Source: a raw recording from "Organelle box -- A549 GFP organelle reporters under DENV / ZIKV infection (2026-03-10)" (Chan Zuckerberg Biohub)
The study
Live A549 human lung adenocarcinoma cells, each well carrying one GFP-tagged organelle marker, were imaged in 3D every 6 h on a spinning-disk confocal in two uninfected wells, a Dengue virus well and a Zika virus well. The collection allows one marker to be compared across these conditions. For this marker there are 16 Dengue, 16 Zika and 29 uninfected fields; fields of one well may overlap and are not independent replicates.

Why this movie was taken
It is one field of the Dengue well (C5), not selected for what it shows. Left: GFP-tagged G3BP1, a marker for stress granules, as a maximum projection that may not span the full cell depth (gamma 0.7, fixed contrast; the brightest parts can saturate). Right: label-free phase, one plane. No channel reports which cells are infected. There are only 4 frames, at 0, 6, 12 and 18 h after the first; filming began a few hours after virus was added, dose not given. Scale 0.353 µm per pixel. Cells can move, divide or detach unseen between frames, and bleaching, drift and focus are uncorrected.

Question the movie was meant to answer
In a well given Dengue virus, do the distribution and brightness of G3BP1 and the shape and number of cells change over 18 h, and how do they compare with uninfected and Zika fields?

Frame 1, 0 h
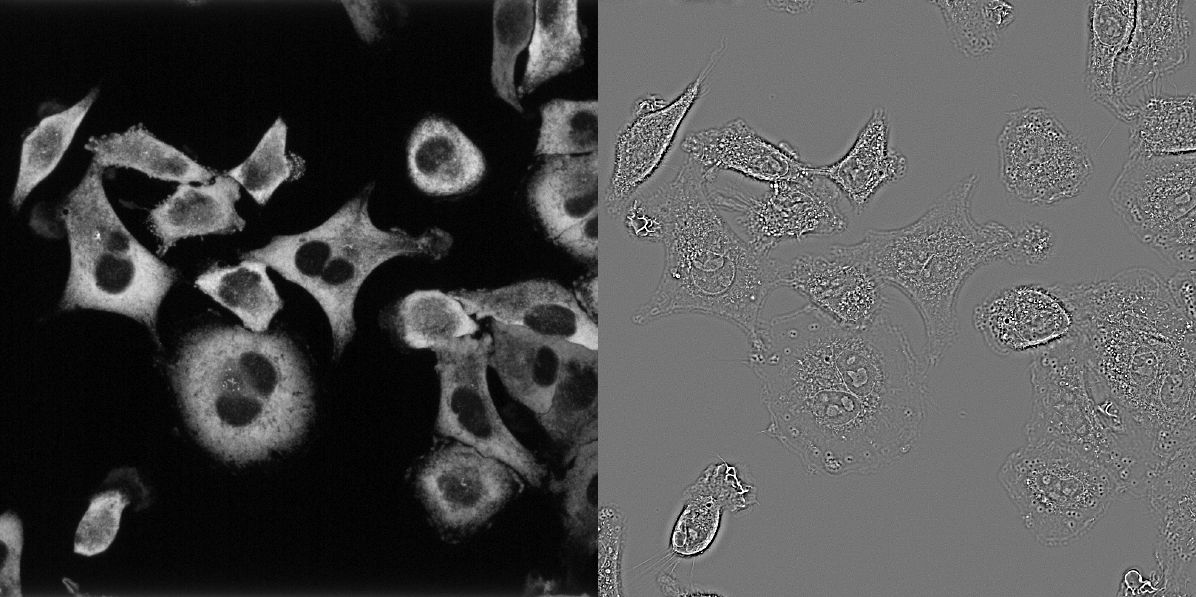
These A549 cells hold most of their G3BP1 dispersed in the cytoplasm, so there is no widespread stress granule response at this time point. G3BP1 is an RNA-binding protein. When stress halts translation, often through eIF2α phosphorylation, mRNA released from ribosomes binds G3BP1 and the two condense into granules. Dengue copies its RNA on remodelled ER membranes, making double-stranded RNA that can trigger this pathway through PKR. In other work, flaviviruses often blunt granule assembly [PMC5225315], and dengue's noncoding subgenomic RNA binds G3BP1 and dampens interferon-stimulated translation [PMC4081823]. The experiment therefore asks whether G3BP1 condenses, stays dispersed or changes in level, and whether cells survive.

The spread cells show smooth cytoplasmic G3BP1 and dark nuclei, as expected for unstressed cells. A large cell with two nuclei has a small cluster of puncta beside them, and its neighbour has a few bright specks. Uninfected cells in this dataset carry similar specks beside their nuclei, so these are probably a baseline accumulation or GFP aggregate, perhaps lysosomal. Several spread cells appear binucleate, probably from failed cytokinesis; paired and lobed nuclei are common in the uninfected fields too, so this need not involve virus. Smaller, compact cells carry blebs or vesicles at their edges, which uninfected cells also do, so they are not a sign of infection. Their nuclei look less dark, probably because cytoplasm above them is projected in. Which cells are infected is unknown.

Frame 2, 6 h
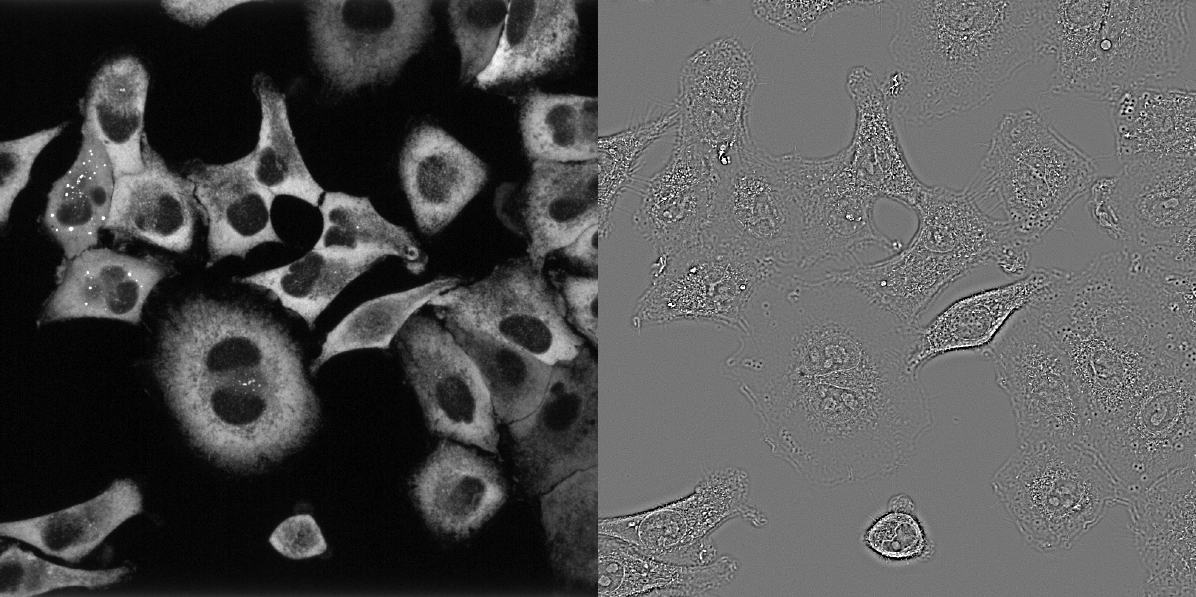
Two neighbouring cells have now condensed G3BP1 into discrete, round foci about 1 µm across, scattered through the cytoplasm, the pattern expected of stress granules. One holds about 25 foci, the other about a dozen. Its one large and one small nucleus suggest the first is the cell that had a few specks at 0 h, though a 6 h gap leaves this uncertain. Both cells' dispersed G3BP1 is smoother than their neighbours' and dimmer than in the two cells touching the first. The foci hold only a few percent of each cell's signal, so granules have not emptied the soluble pool, and the lower level is better explained by expression or cell thickness. Touching cells remain diffuse, so the trigger is probably inside individual cells. Double-stranded viral RNA acting through PKR is one candidate. Stress from culture or imaging alone is less likely, because three uninfected fields filmed the same way show no such cells at any time.

The giant binucleate cell keeps its small cluster between the nuclei, which favours a stable perinuclear accumulation over a new stress response. Most of the compact, blebbed cells have apparently flattened and spread, and cell loss is not evident here.

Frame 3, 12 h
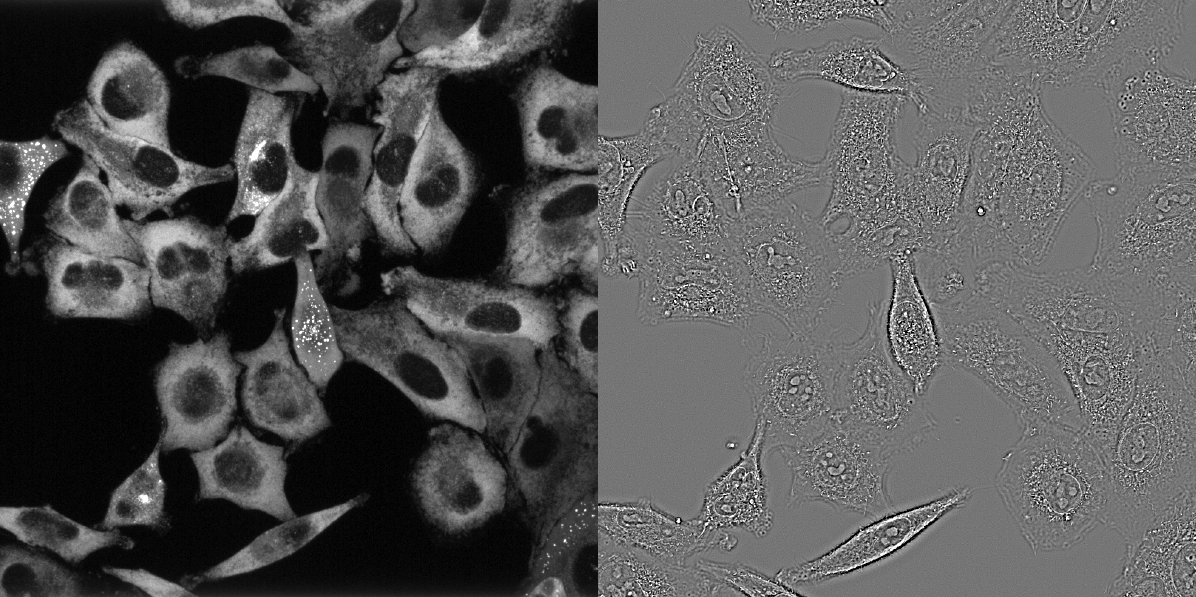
G3BP1 condensation remains confined to a few cells, but which cells show it has changed. A thick spindle-shaped cell, perhaps the elongated one that was diffuse at 6 h, now holds about 50 small round foci. A cell at the left edge of the field and another in the lower right corner also carry discrete foci. The dim cell with a budded nucleus, touching the corner cell, stays diffuse. The cells now where the earlier granule-bearing pair lay are mostly diffuse; the lower one keeps the block-like outline of the earlier granule cell. Either its granules dissolved as translation recovered or the cells moved. Earlier work reported a few sporadically oscillating granules in dengue-infected liver cells, although a later study of the same line found none [PMC5225315]; something similar is possible here but untested.

One cell has a dense, irregular mass about 8 by 6 µm against its nucleus plus scattered specks, and a compact cell at the lower left holds a smaller clump about 4 µm long with specks. Both are unlike discrete round granules; coalesced granules, aggregates or lysosomal GFP could explain them.

The giant binucleate cell is no longer recognizable, and three smaller cells occupy its area, so it may have divided, perhaps multipolarly, or moved away. I can no longer test whether its cluster was stable. Widespread cell loss is still absent.

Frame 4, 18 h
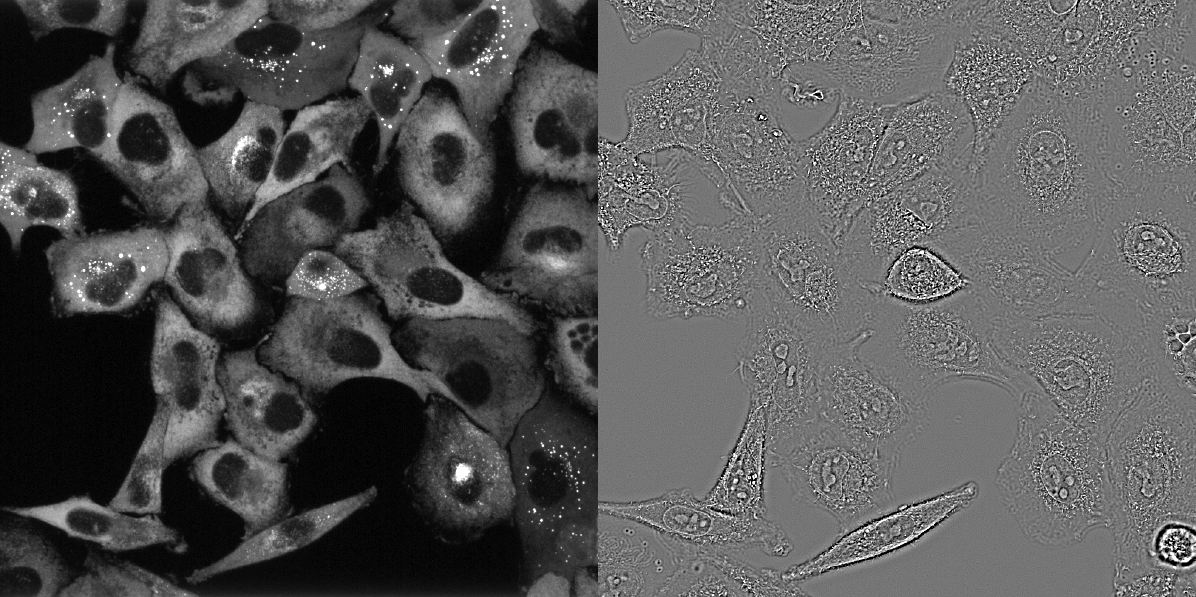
G3BP1 condensation has spread: about eight cells now carry discrete round foci, against roughly four cells with foci or clumps at 12 h. The clearest new responder is the dim cell with a budded nucleus at the lower right, which was diffuse at 6 and 12 h and now holds about 40 foci. The left-edge region still has foci and the spindle cell, now compact, probably does too, which favours persistence. The block-shaped cell at the left of the group has foci where a similar cell had them at 6 h and lacked them at 12 h, so loss and re-formation remains possible if it is one cell. The lower-left cell has apparently lost its clump.

Individual foci are still about 1 µm, but in several cells they now gather into clumps beside the nucleus. Touching neighbours stay diffuse, so the trigger still looks cell-specific. Rising viral RNA activating PKR fits the timing. Three uninfected fields show no such cells at any time, while a Zika field and another Dengue field do, so general culture or imaging stress is less likely.

The irregular perinuclear mass persists as a crescent, and a cell at the lower right has gained a compact mass about 6 by 5 µm with fine puncta around it. Two or more cells without round foci also show a hazy G3BP1 patch beside the nucleus. In Zika-infected liver cells G3BP1 strongly colocalises with double-stranded RNA [PMC6613768], so these patches could mark replication sites; that is a guess here. One cell at the edge contains large vacuoles, and one rounded, refractile body poor in G3BP1 may be a dying cell, but most cells remain spread.

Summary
G3BP1 normally stays dispersed in the cytoplasm. When stress stalls translation, mRNA released from ribosomes binds it and the two condense into stress granules. Double-stranded Dengue RNA can trigger this through PKR, although flaviviruses often restrain it.

At 0 h these A549 cells held G3BP1 mostly diffuse, with a few specks like those in uninfected cells. Discrete foci filled two neighbouring cells by 6 h. About four scattered cells had foci or clumps by 12 h, and about eight had discrete foci by 18 h, when several had foci clumped near the nucleus. Most cells, including ones touching responders, stayed without round foci. Some cells probably kept foci between 12 and 18 h, others apparently lost or re-formed them, so persistence and turnover both remain possible. A few cells built dense perinuclear masses unlike typical granules, and by 18 h others had a hazy perinuclear G3BP1 patch.

Compact, blebbed cells seen at 0 h mostly gave way to spread ones, and the group grew denser. At 18 h one cell was vacuolated and one rounded body may be a dying cell.

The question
Largely answered for this field, tentatively for the comparison. G3BP1 distribution changes clearly in a minority of cells. None of three uninfected fields, from two wells, shows a foci-filled cell at any time, only single specks beside nuclei. One Zika field and a second field of the Dengue well (which may overlap) gain foci and perinuclear masses on a similar schedule. The foci therefore go with the virus wells rather than with culture or imaging alone, and are not specific to Dengue. Infected cells are unmarked and there is one well per virus, so no single cell's foci can be assigned to infection.

Typical G3BP1 brightness over cell area falls about 24% in 18 h, like the other Dengue field (22%) and the Zika field (26%), against 6 to 14% in the uninfected fields. Lower G3BP1, flatter or more crowded cells and bleaching could all contribute; gamma was undone, but projection and a few fields limit this.

Cells cover 34% of the field at 0 h and 65% at 18 h, close to uninfected fields (37–45% to 63–66%), so spreading, division and immigration outweigh any loss. The Zika field gains less (38% to 46%) and shows shrunken, vacuolated cells at 18 h, a stronger shape change than here.

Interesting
1. Dim diffuse G3BP1 preceded foci in one cell but is not required. A lower-right cell with a budded nucleus was diffuse at 6 and 12 h, at about half the field's typical brightness by 12 h, then held about 40 foci at 18 h; its neighbour in the corner had foci at 12 h. The first responders at 6 h were brighter than typical for the field. Foci held only about 3 to 13% of a cell's signal in five cells measured, so they do not explain dim cytoplasm. Moderate confidence in the identity. Test: frequent imaging with total G3BP1 per cell measured before foci appear.

2. Dense perinuclear masses appear in two cells by 12 h, one of which apparently lost its clump, and in another by 18 h. Similar masses form in the Zika and second Dengue fields but not in the uninfected ones, so they probably belong to the response in virus wells. They could be coalesced granules, aggregates, lysosomal GFP or G3BP1 at viral replication sites; in Zika-infected liver cells G3BP1 colocalises with double-stranded RNA [PMC6613768]. Test: stain for eIF3 or poly(A) RNA, LAMP1, and Dengue NS3 or double-stranded RNA; add 1,6-hexanediol or cycloheximide.

3. Three smaller cells, each apparently with one nucleus, occupy the giant binucleate cell's place at 12 h, with together about three quarters of its area and G3BP1 signal. A multipolar division could explain this, showing that this cell still cycled; migration could too. Low to moderate confidence. Test: image every 10 minutes with a histone marker, in infected and uninfected wells.

